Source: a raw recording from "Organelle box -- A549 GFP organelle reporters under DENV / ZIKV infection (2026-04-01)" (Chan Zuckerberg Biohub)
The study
Live A549 human lung adenocarcinoma cells, each well carrying one GFP-tagged organelle marker (SEC61B, TOMM20, EEA1 or CLTA), were imaged in 3D every 6 h on a spinning-disk confocal, uninfected or infected with Dengue or Zika virus, with two replicate wells of each.

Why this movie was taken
It is one uninfected control field (well A2) of 18 filmed with this marker in wells A1 and A2, for comparison with the infected wells. Nobody chose it for what it shows. Left: GFP-SEC61B, marking endoplasmic reticulum, as a maximum projection that may not span the cells' whole depth (gamma 0.7; brightest parts can saturate). Right: label-free phase of the same field, one plane, reconstructed from brightfield. No channel reports infection, and the predicted nucleus and membrane channels are not shown. Four frames, at 0, 6, 12 and 18 h after the first; filming began a few hours after virus was added to the infected wells. 0.352 µm per pixel. Contrast is fixed; bleaching, drift and focus are uncorrected. Cells can move, divide or detach unseen between frames, and fields of one well may overlap.

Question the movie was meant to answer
Without virus, what do the SEC61B signal and the cells' shape, number and arrangement look like over 18 h, and does anything change?

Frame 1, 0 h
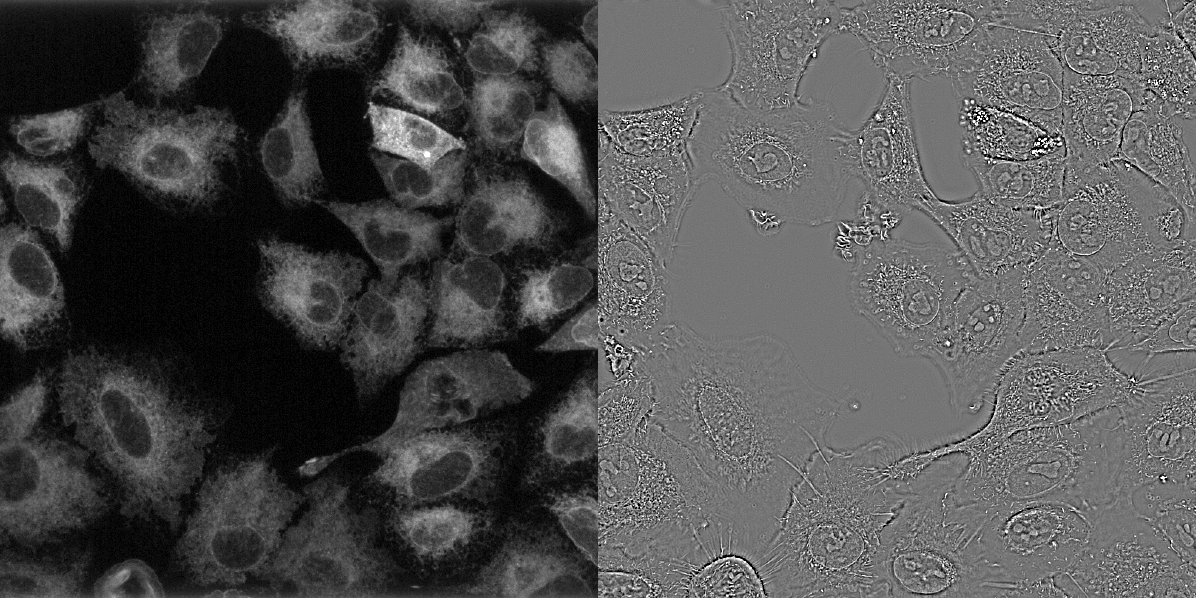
These A549 lung carcinoma cells are growing as an incomplete epithelial sheet, and each carries GFP on SEC61B, a small tail-anchored subunit of the translocon that passes new proteins into or across the ER membrane. The marker therefore reports the ER membrane system: the nuclear envelope, the crowded ER around it and the tubules that motors and microtubules draw outward. Dengue and Zika viruses are known to rebuild this membrane into replication compartments, so this uninfected field shows how far the ER and the cells change through ordinary growth, crowding and migration.

Most cells have the ER of healthy interphase: outlined nuclear rims, the densest signal beside the nucleus and a lacy network at the edges. Around the large open space, phase shows thin lamellae reaching beyond the bulk of the ER, as expected where actin-driven protrusion leads and ER follows.

Two cells differ and are probably dividing. One at the gap has smooth, nearly uniform ER around two dark patches, no oval nuclear rim, short fibres along its border and a long narrow process; another, cut by the lower edge, is rounded and ringed by retraction fibres. Known mitotic cells clear ER from the spindle region (PMC9066052) and hang on retraction fibres (PMC9106588), but no DNA marker confirms it here. The brightest cell is compact, with granules at both ends in phase and one compact SEC61B spot, so it may be stressed rather than simply expressing more.

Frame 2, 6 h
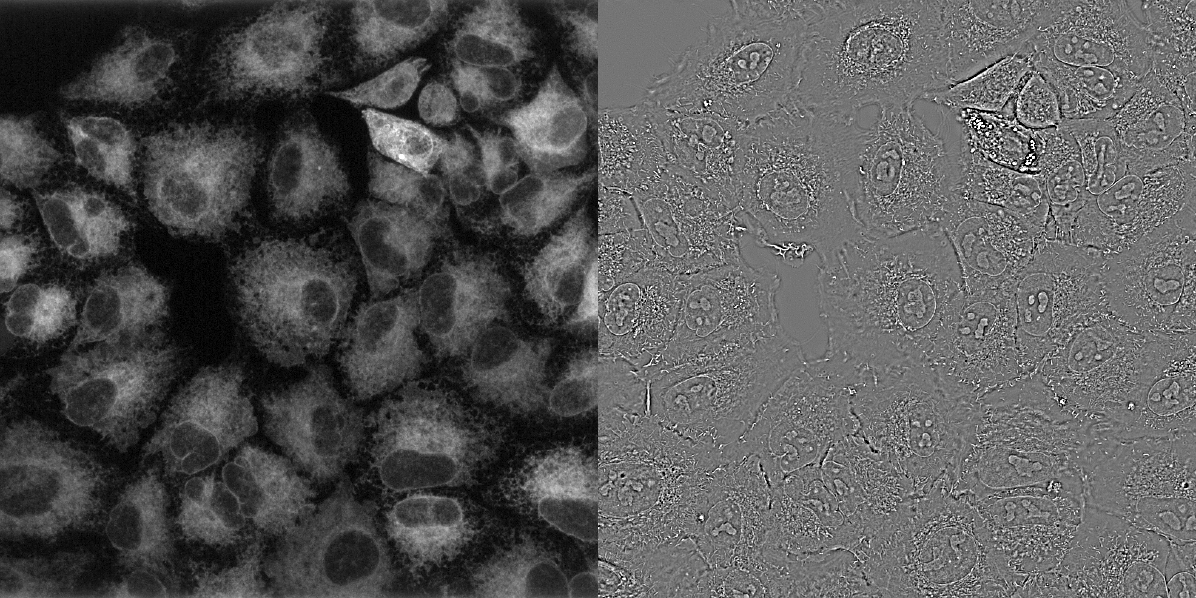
The sheet is closing its open space, with cells from several sides spreading and migrating into it. Cell-free ground has fallen from about 16% of the field to about 3%: the large gap is now a narrow slit, and phase shows thin lamellae almost meeting across places where the ER is still faint. Several cells bordering the slit keep their nucleus toward the rear and most of their ER on the side facing the free space. This polarity is typical of migrating cells, in which actin flow or microtubule motors position the nucleus behind the front.

Cells are also more numerous, about 48 against 37 counting those cut by the edges. Beside the brightest cell sit two small, smooth ones of similar marker level, one still rounded and about 14 µm across, probably recent daughters that have yet to respread. Division therefore probably contributed, though no mitosis was caught here and cells may have entered from outside. The smooth-ER cell that carried the long process is no longer recognisable, and ordinary reticular cells fill its place; it may have finished dividing, but its descendants cannot be traced with confidence.

The ER remains reticular around clear nuclear rims, without new clumping, so rearrangement of cells has not required its collapse. What appears to be the same brightest cell keeps its granules and its compact SEC61B spot, and is still attached, arguing against rapid death.

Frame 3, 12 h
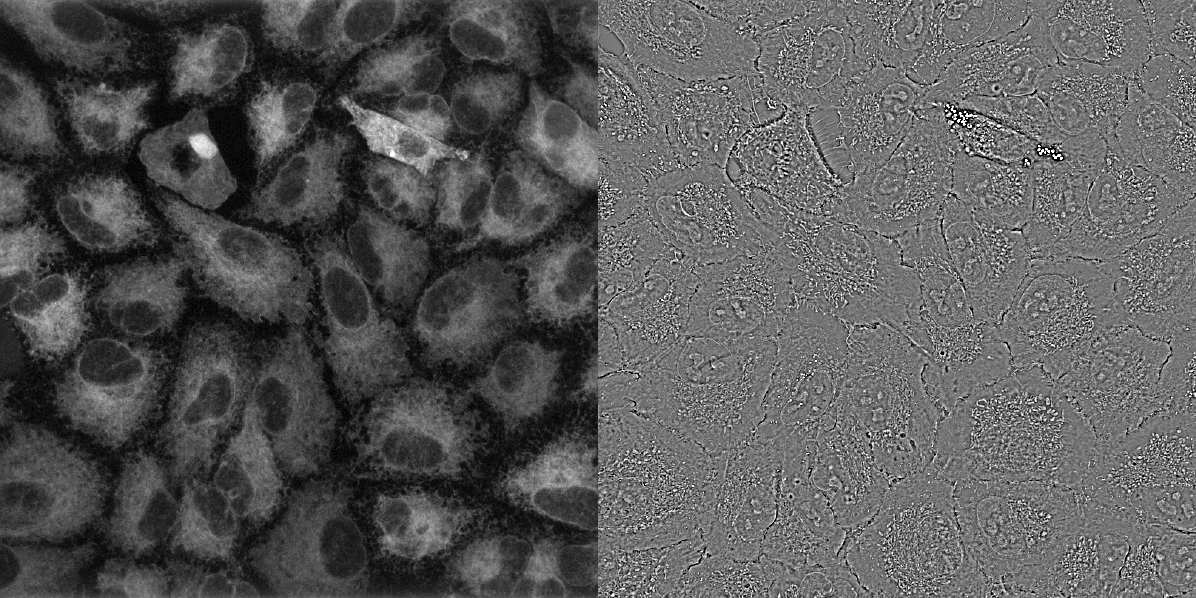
The sheet has essentially closed: cells have spread and migrated into the central slit, one stretched obliquely across its former upper part, and phase now shows neighbours meeting along nearly continuous borders. Their ER has followed, with lacy edges approaching one another and nuclear rims still clear. Cell number has hardly changed since 6 h, about 49, so spreading probably did most of this last closure.

One cell departs from this. It has pulled in to an angular outline, opening small spaces around itself, and parallel retraction fibres in phase still anchor one side. Its SEC61B signal is nearly uniform, with no nuclear rim and a dark central zone in which phase shows a short bar of strands. Together these suggest mitosis, the bar being perhaps a chromosome plate in an ER-free spindle zone (SEC61B is known to be absent there, PMC9066052). Its position suggests it was the broad, reticular cell there at 6 h. Mitosis does not readily explain the compact, very bright body, tens of square micrometres, beside the dark zone. That body could be stacked ER membrane, which overexpressed ER proteins can form (PMC2737311), or material gathered in a dying cell. Infection cannot explain it here.

The persistently brightest cell has drawn its ends out into thin tips, without becoming longer overall. It keeps the refractile granules seen at both ends since 0 h and its small bright SEC61B spot, suggesting a lasting condition rather than a new one, and it remains attached.

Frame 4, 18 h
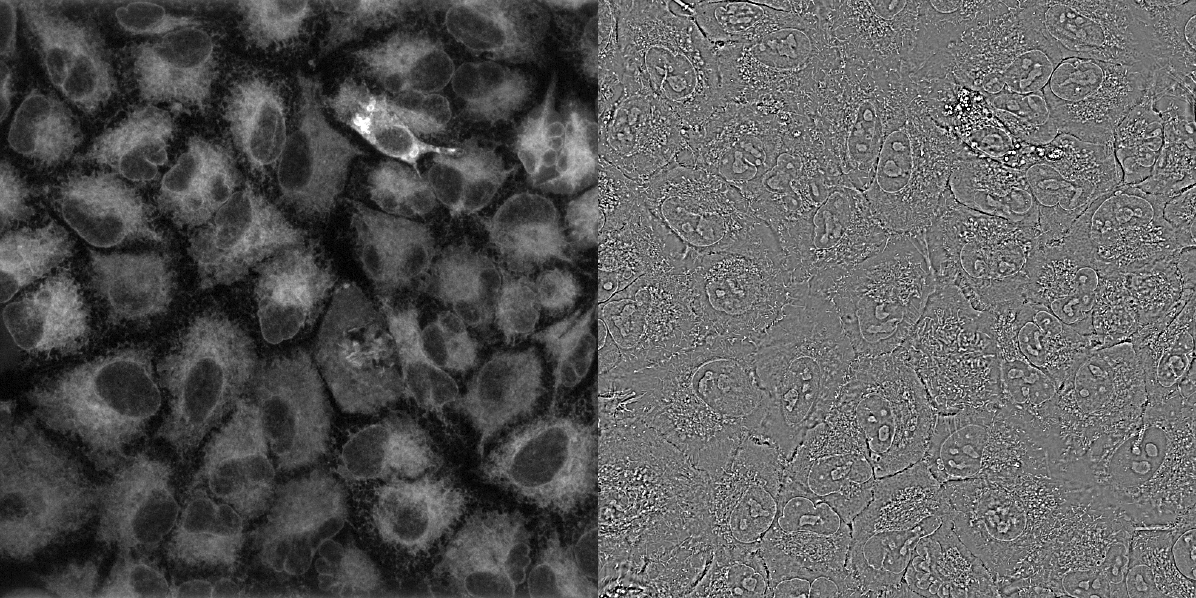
The monolayer has moved from closing its gap to packing and reshuffling. Cells touch along most borders in phase and number about 57, against about 49 at 12 h. Crowding is greatest on the right-hand side, where about seven cells occupy ground held by three, including two small rounded neighbours that may be recent daughters. Division probably contributes, though migration could too. The stretched cell over the former slit is less distinct; a shorter reticular cell close by may be the same one. Most ER stays reticular around clear nuclear rims. Several nuclei are lobed or accompanied by small extra compartments, not unusual in a carcinoma line.

The angular cell is gone from its site, where two reticular cells without a bright body now sit. They could be its daughters, but neighbours also moved, so division, departure and death remain open. To the right of the former slit, where a reticular cell lay at 12 h, another smooth-edged cell has a nearly uniform, dim signal, no oval nuclear rim and tangled central strands of ER among dark gaps. It is probably in mitosis, its ER caught between chromosomes, though a separate ER abnormality is possible.

The brightest cell now shows SEC61B-rimmed rings and a large new clump beside an intact nuclear rim, probably ER-derived vacuoles or whorls from stress or overexpression. Such isolated ER abnormalities therefore arise without virus.

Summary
These A549 cells join migration and probably proliferation to rebuild an epithelial sheet, while SEC61B shows their ER being carried along and reshaped. At 0 h spread cells bordered a large gap, with thin lamellae reaching past a lacy ER. By 6 h the gap had become a slit, faced by cells whose ER lay toward the free space and whose nuclei lay behind. By 12 h it had essentially closed, and by 18 h neighbours were packed and had rearranged. Cell-free ground fell from about 16% of the field to 3% and then almost none, and hand counts including cut cells ran about 37, 48, 49 and 57, through division, entry or both. Most cells kept clear nuclear rims, dense perinuclear ER and a reticular edge, so closure did not require lasting ER collapse. A few departed from this: smooth, nearly uniform cells at 0, 12 and 18 h, probably mitotic, and one persistently bright cell whose ER carried rings and a new clump by 18 h.

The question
Partly answered. Without virus, most cells keep a reticular SEC61B pattern in all four frames, and mean signal over ER-covered area is nearly constant. What changes is density and arrangement: open space is lost between 0 and 12 h, and cells become smaller and more crowded by 18 h. Rare ER abnormalities occur anyway, most clearly at 12 and 18 h, so one bright clump or vacuolated cell is not evidence of infection. Large, very bright ER bodies numbered one or two per frame here and none or one in three other control fields (two of which overlap), against 16 at 12 h and 12 at 18 h in one dengue field. Widespread bodies beside nuclei are therefore the more telling sign, as expected where flaviviruses gather ER into perinuclear compartments (PMC10754076); one Zika field showed few by this measure. The 6 h gaps prevent secure tracking, so divisions, deaths and migration cannot be separated, and the remaining control fields are needed for a rate.

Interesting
First, the smooth cells at 0, 12 and 18 h lack an oval nuclear rim and have dark central zones, the first two have retraction fibres, and a rounded, fibre-anchored cell is cut by the edge at 0 h. Clearly cleaving cells in other control fields have the same smooth ER, and GFP-SEC61B is known to be absent from the mitotic spindle zone (PMC9066052), so mitosis is likely (moderate confidence). It does not readily explain the bright body at 12 h, which is absent from that site at 18 h. Imaging every 5 min with a DNA dye would test this.

Second, the brightest cell survives 18 h. Its granules and compact SEC61B spot are present from the start, whereas the large clump appears only by 18 h. Reporter overload is plausible, but stress could come first (low to moderate confidence). Correlative electron microscopy, BiP or CHOP staining and graded expression would separate them.

Third, some nuclei are lobed or multi-chambered, notably in another bright cell at 18 h, and similar nuclei are common in the other control fields, so they belong to this line or its culture rather than to infection. They could reflect faulty mitosis or crowding, though projection of overlapping cells could mimic them (low confidence). Lamin and DNA staining in 3D, with lineage tracking, would decide.

